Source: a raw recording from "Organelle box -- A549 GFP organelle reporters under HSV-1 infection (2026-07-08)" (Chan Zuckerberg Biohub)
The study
Live human lung adenocarcinoma cells (A549), each well carrying one GFP-tagged organelle marker (SEC61B, TOMM20, TOMM70, PEX3 or ATP1B3), were left uninfected or infected with mCherry-tagged herpes simplex virus 1 (HSV-1) at MOI 3 and imaged every 3 h on a spinning-disk confocal.

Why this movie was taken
It is one of 32 infected fields (wells B4, C4) filmed with the PEX3 marker, alongside 18 uninfected fields (A4, D4), collected to follow organelles with and without virus. It was not chosen for what it shows and may be uneventful. Top left: GFP-PEX3 (peroxisomes), maximum projection that may not span the whole cell depth. Top right: label-free phase, one plane. Bottom left: viral mCherry, which fills infected cells, one plane. Bottom right: Hoechst (DNA), one plane. Seven frames at 0, 3, 6, 9, 12, 15 and 18 h after virus addition; 0.351 µm per pixel. Fluorescence is reduced in size, with fixed contrast and gamma 0.7; the brightest parts can saturate. Bleaching, drift and focus are uncorrected. Cells can move, divide or detach unseen between frames.

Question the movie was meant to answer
Do peroxisome distribution, cell shape, nuclear DNA staining and viral mCherry signal change over 18 h after virus addition, and if so when and in which cells?

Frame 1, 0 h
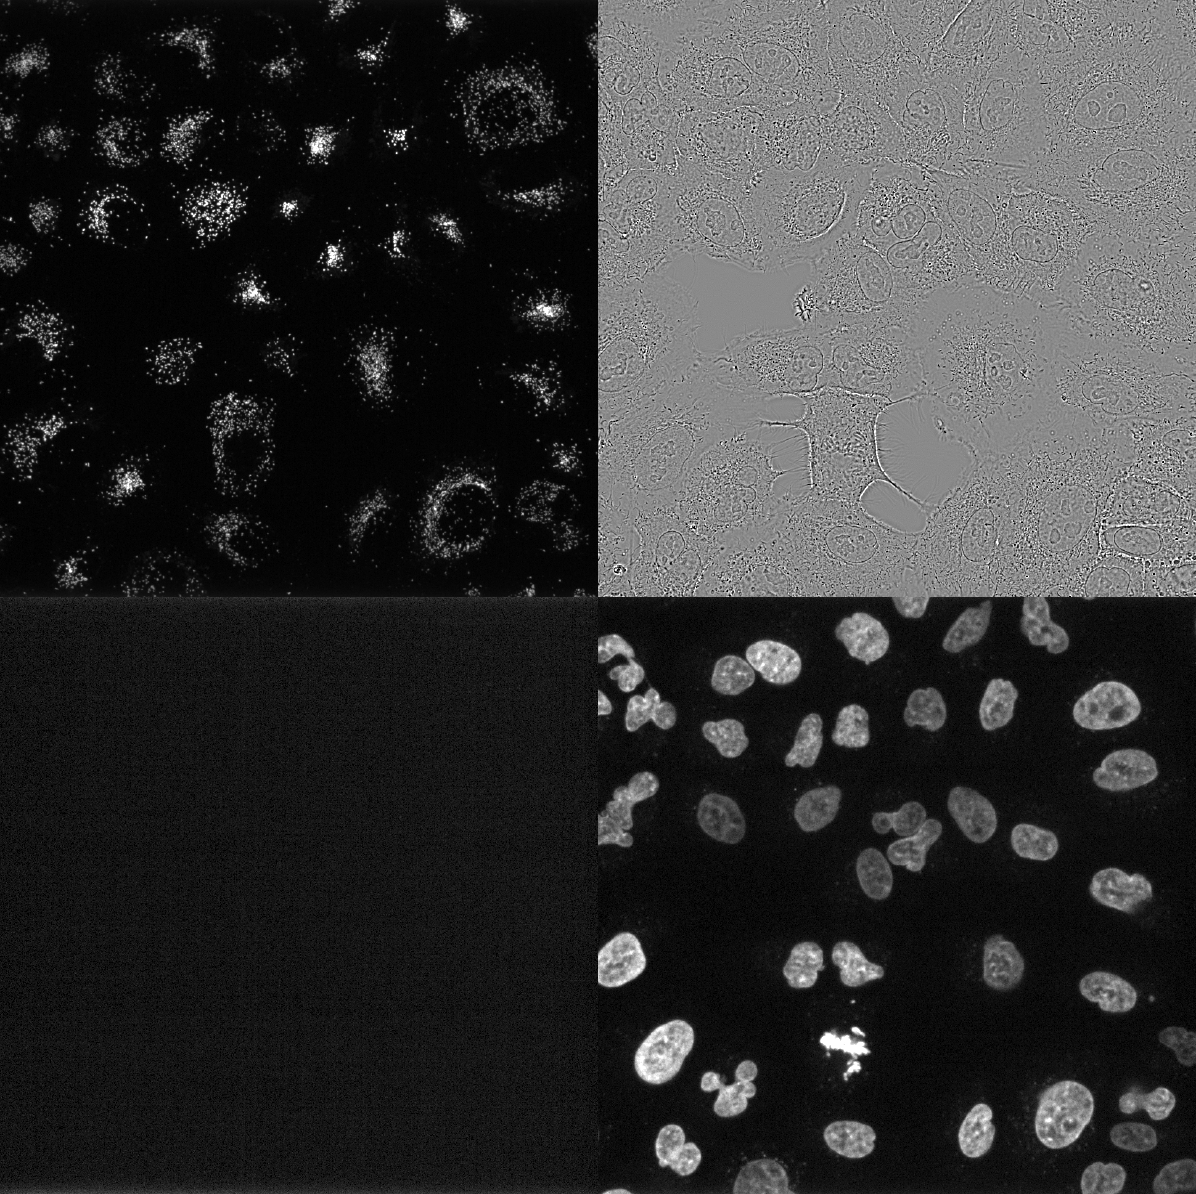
These A549 cells form a nearly confluent epithelial sheet of flat, well-spread cells with a few open gaps. PEX3 sits in the peroxisome membrane and helps insert other membrane proteins, so each GFP dot reports one peroxisome or a tight group. Peroxisomes oxidise fatty acids, handle peroxide, and in other work serve as a platform for antiviral MAVS signalling. Microtubules and their motors position them. HSV-1 is known to deliver its DNA through nuclear pores, express its genes in waves and replicate in the nucleus, displacing host chromatin and remodelling the cytoskeleton; the experiment asks whether peroxisomes and cell shape follow.

At 0 h no cell shows mCherry above background, as expected before viral genes are expressed; this cannot tell which cells have taken up virus. Peroxisome layout already varies: some cells gather them into a compact cluster, probably near the centrosome, while others spread them around the nucleus. Interphase nuclei keep textured chromatin and dark nucleoli. Several are lobed or fragmented-looking before infection could act, so nuclear shape alone will be a poor infection marker. One cell beside the gaps is in mitosis, probably prometaphase: its chromosomes are intensely condensed, its margins have pulled in leaving retraction fibres, and its peroxisomes surround the chromosomes.

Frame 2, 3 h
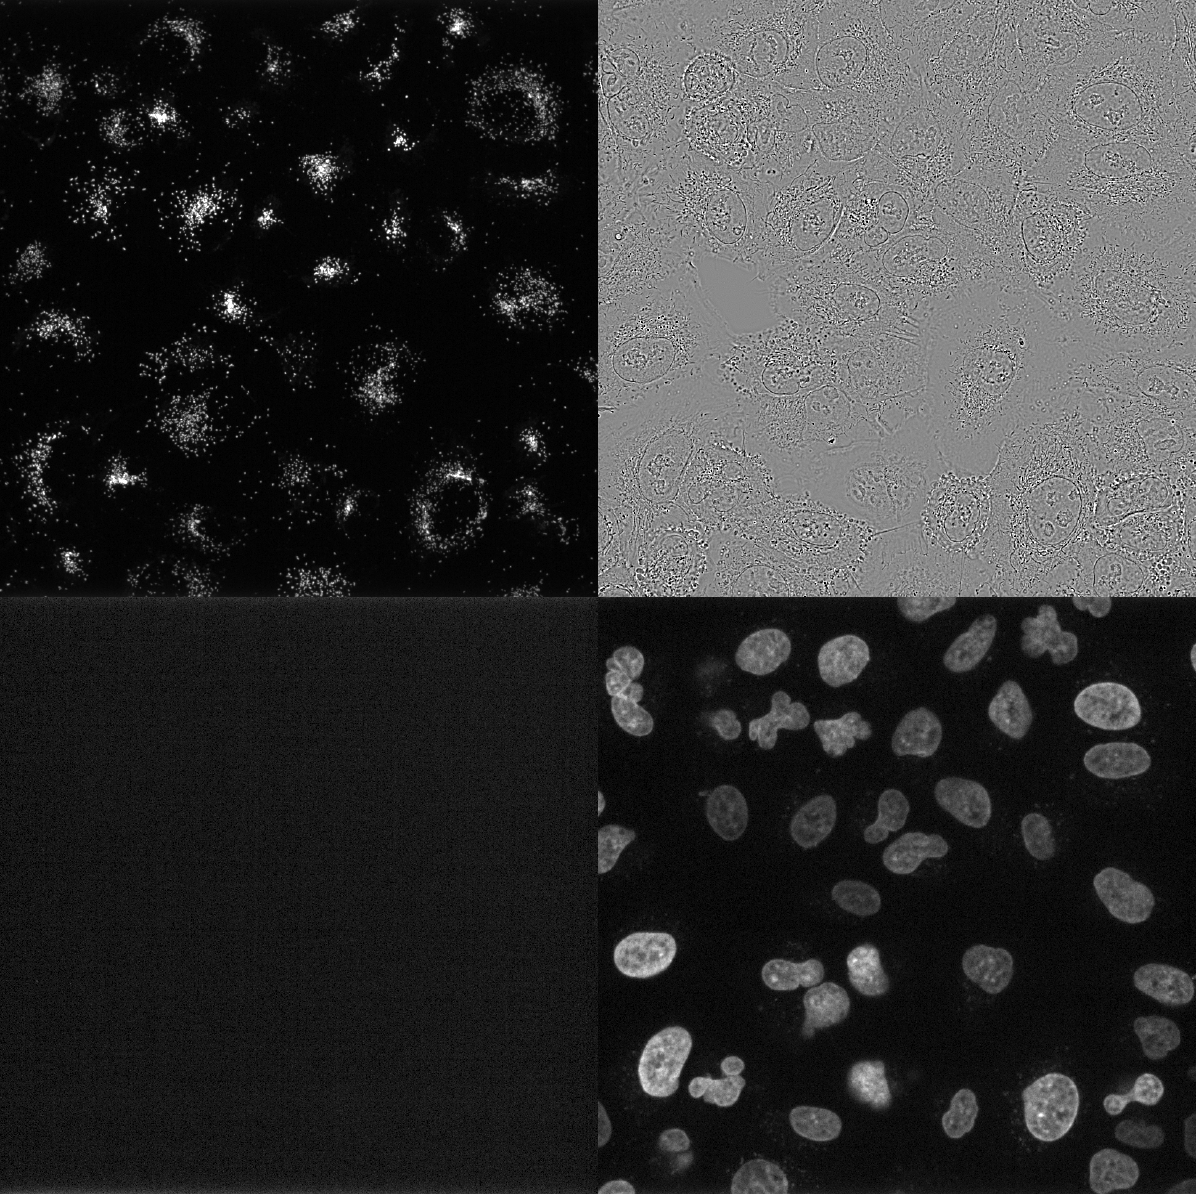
The dividing cell has finished mitosis and its daughters are re-entering interphase. The condensed chromosomes are gone, and two bright nuclei with decondensed chromatin, probably the daughters, flank their former site. Peroxisomes lie around both, as expected if each daughter inherits part of the parent's set. One daughter has apparently flattened into the adjoining gap, and the other gap has narrowed as neighbours spread or shifted, so the sheet is still growing and motile. Uninfected fields also close gaps over this interval.

No cell yet shows mCherry above background. With HSV-1, 3 h is early enough for viral genes to be active before the reporter is detectable, so this does not rule out infection. Peroxisomes keep their mix of compact and perinuclear layouts. One formerly even array now has a denser centre, and a large ring has gained a bright patch, perhaps ordinary motor-driven transport. Near the top, one rounded, granular cell has only a blurred nuclear signal, so it has probably lifted out of plane; without mCherry, this cannot be attributed to virus. Nuclear Hoechst has dropped by about 40%, against a change of +10 to -16% in three uninfected fields. Bleaching alone would not explain the excess, but dye handling or focus still might, so an early viral effect on chromatin is only possible.

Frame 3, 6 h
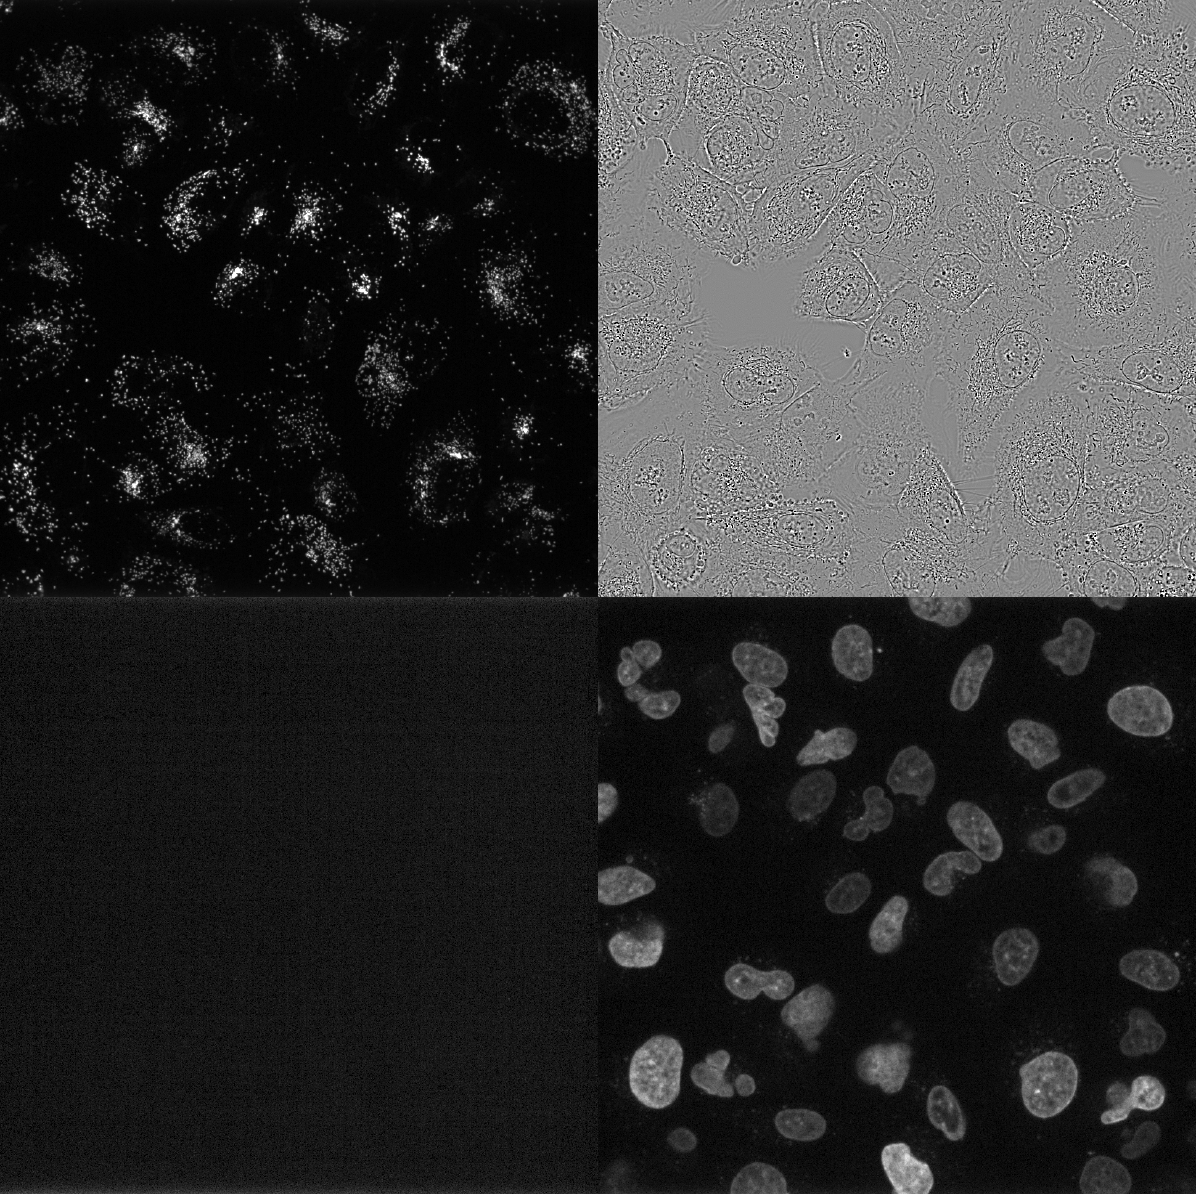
The infected sheet begins to diverge from healthy cells before the reporter appears: at 6 h every cell's mCherry remains at background, yet chromatin is already changing. Nuclear Hoechst is now about 63% below its starting level, while three uninfected fields stay within -28 to +4%. In at least two nuclei the dye has gathered into a rim around a darker interior; one of these can be followed and still had evenly textured chromatin at 3 h. Viral replication compartments are known to push host chromatin outward as they grow, from about 4 h in Vero cells (PMC6832731), so these cells are probably already replicating viral DNA. Dark nucleoli persist in several others.

The cells remain motile. The gap that had narrowed reopens to about its original area as bordering cells withdraw, and small new gaps open at other margins, whereas uninfected sheets keep closing. The probable daughters each shift only 6 to 8 µm, in roughly opposite directions. Several lobed nuclei change outline, one into an elongated chain of lobes, suggesting pliable nuclei deformed by cytoskeletal forces.

Peroxisomes are redistributed without a common direction. One central array becomes a crescent beside its nucleus, while the large ring's bright patch disperses, consistent with ordinary, reversible transport.

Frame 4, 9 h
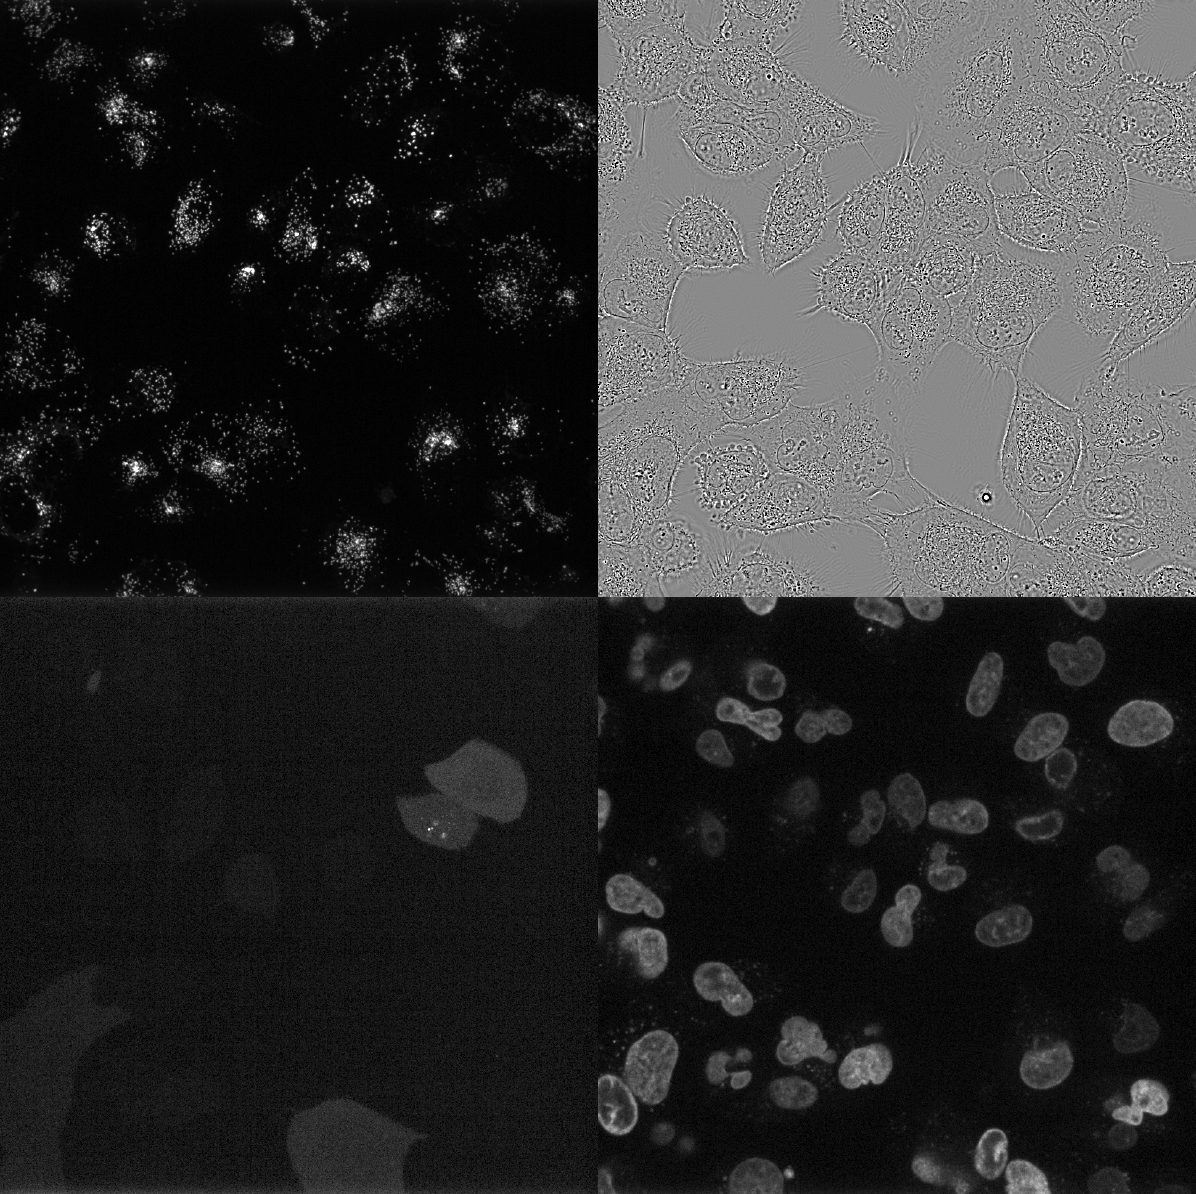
Viral reporter expression has become detectable between 6 and 9 h, so infection is productive enough to drive mCherry in a subset of cells, covering about 10% of the sheet. Two neighbouring cells are brightest, broader cells are weaker, and several are barely above background. This asynchrony probably reflects differences in viral dose, timing of entry or events inside the nucleus. Bright mCherry puncta in one of the pair could be reporter aggregates or viral assemblies.

In that bright pair, Hoechst outlines the nuclear edge around a darker interior, consistent with chromatin displaced by expanding viral replication compartments. Rims, some with bright internal bands, also mark nuclei in two weaker mCherry-positive cells, and one rimmed nucleus lies in a cell only just above background. Chromatin displacement therefore does not wait for strong reporter signal.

Many cells pull inward, leaving retraction fibres, and empty area rises from about 4% to 15% of the field. Two other infected fields open up in the same interval, whereas uninfected fields continue to close, so infection of the culture is the likely cause. Because mCherry-negative cells also retract, the response probably begins before the reporter is visible, or reaches bystanders. Infection may weaken adhesion or alter actomyosin tension. Peroxisomes crowd around nuclei in several narrowed cells, probably partly because cytoplasm contracts; the reporter-positive cells share no single layout.

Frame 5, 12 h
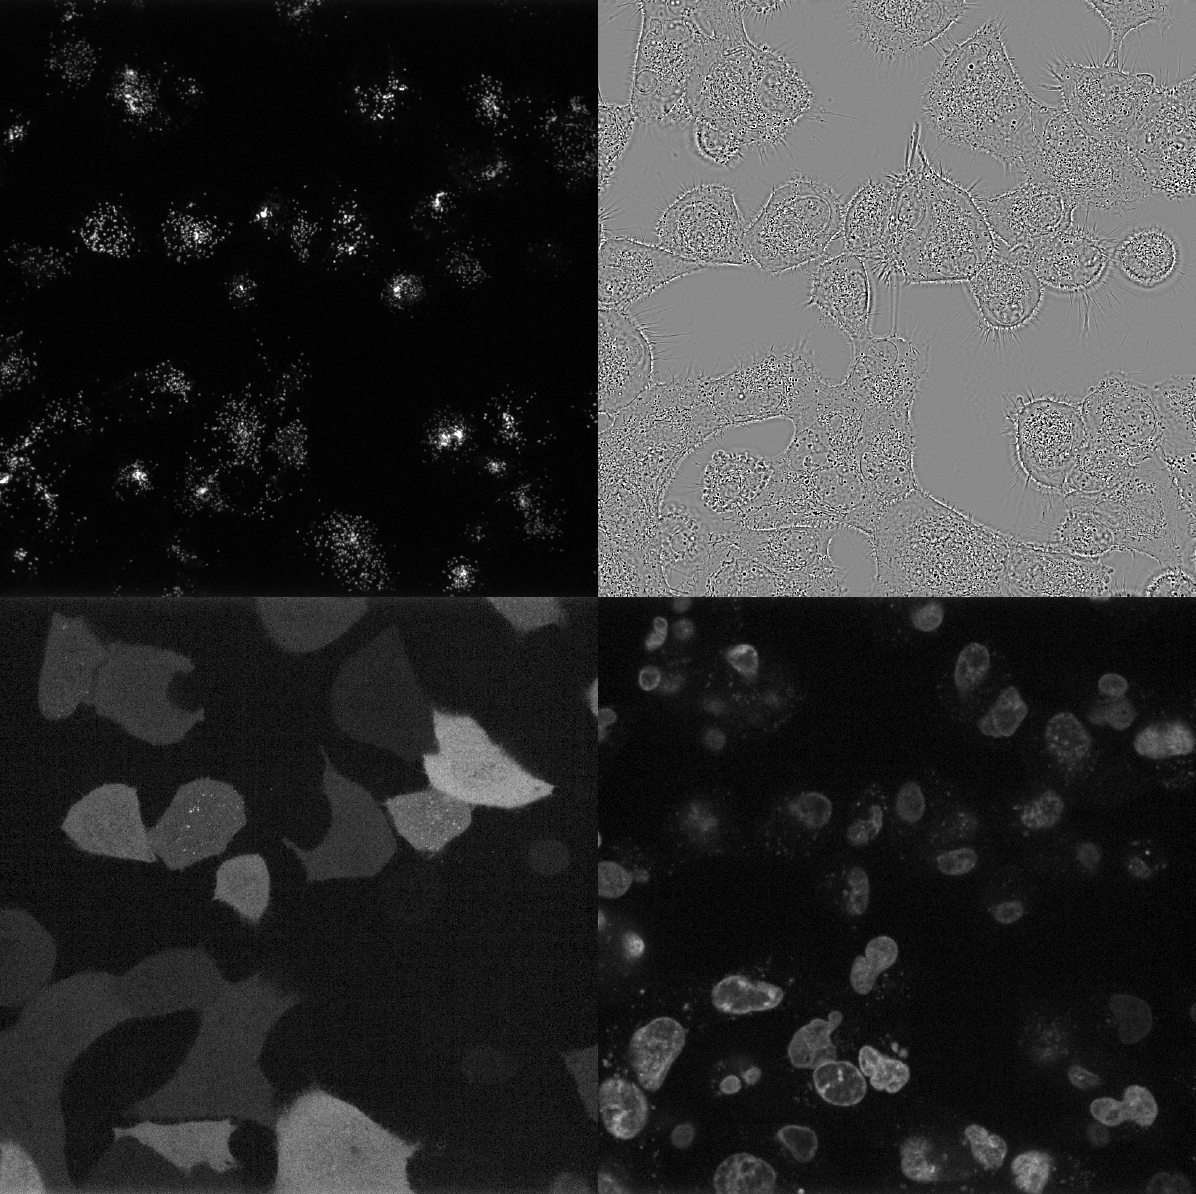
Viral gene expression is now widespread: between 9 and 12 h reporter-positive cells rise from about 10% to nearly half of the cell-covered area, and the first bright pair strengthens. At MOI 3 most cells probably received virus at the start, so this wave more likely reflects uneven onset than spread of new progeny, though spread is possible. In other cells infected together, mCherry onset varied by more than 3 h (PMC5671993). Reporter puncta in one of the pair are now finer and more numerous, and similar ones appear in other cells; they may be viral assemblies or aggregates.

Chromatin displacement spreads with expression. Several nuclei in the newly positive lower sheet now show Hoechst rims, dark interiors and bright internal bands or clumps. The first pair's clean rims give way to patchy staining, either further reorganisation or a section grazing the nuclear surface.

Cells contract further and gaps widen to over 20% of the field, yet rounding does not track reporter level. The brightest cell stays spread, while two rounded neighbours and a shrunken granular cell have little or no mCherry, perhaps delayed or poorly expressing infections.

Peroxisomes remain compact in one of the bright pair but scattered in the large bright cell below. Across the field, resolvable PEX3 dots are about 40% fewer than at 6 h, probably because crowding in thicker, rounded cells merges them or lifts them out of depth.

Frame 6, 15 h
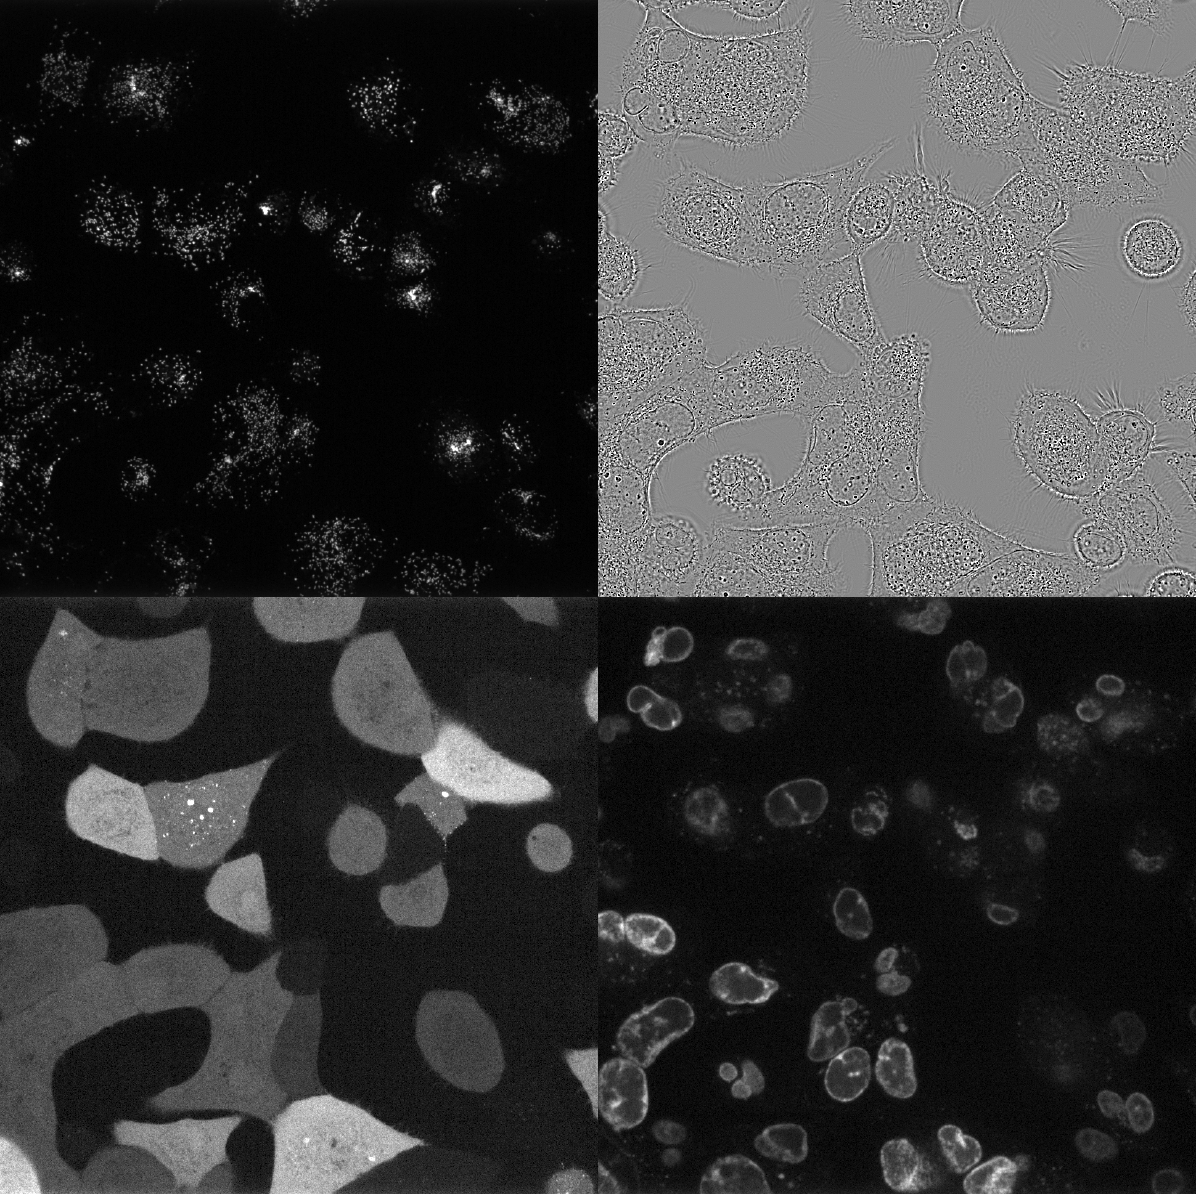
Infection continues to progress on staggered schedules: most expressing cells brighten, and several dark or faint ones, including the isolated rounded cell, now clearly fill with mCherry. That favours late reporter onset as the reason this rounded cell looked negative. The shrunken granular cell stays dark.

Many more nuclei, especially in the reporter-positive sheet, now show Hoechst rims around dark interiors, some crossed by bright bands. Chromatin is probably pressed outward and between expanding viral replication compartments, though nuclear folds could also make bands.

Some cells may have fused. Near the top, one broad cell with even mCherry now holds three nuclei around a common centre and one peroxisome array. Several separate cells lay there at 9 h, and a dark cell still indented its edge at 12 h. At the upper margin of the bright pair, two cells with a visible border at 12 h now look like one granular, faintly positive body with several nuclei. Virus-induced fusion fits, but overlap or lobed nuclei could mimic it.

In the cell with the most puncta, dozens of reporter foci persist as the cell brightens, the largest about 2 to 3 µm across. Its clustered peroxisomes spread through the cytoplasm as it extends a long process. Other positive cells keep compact clusters. Retraction is not one-way either: some cells broaden while a formerly broad central cell rounds up.

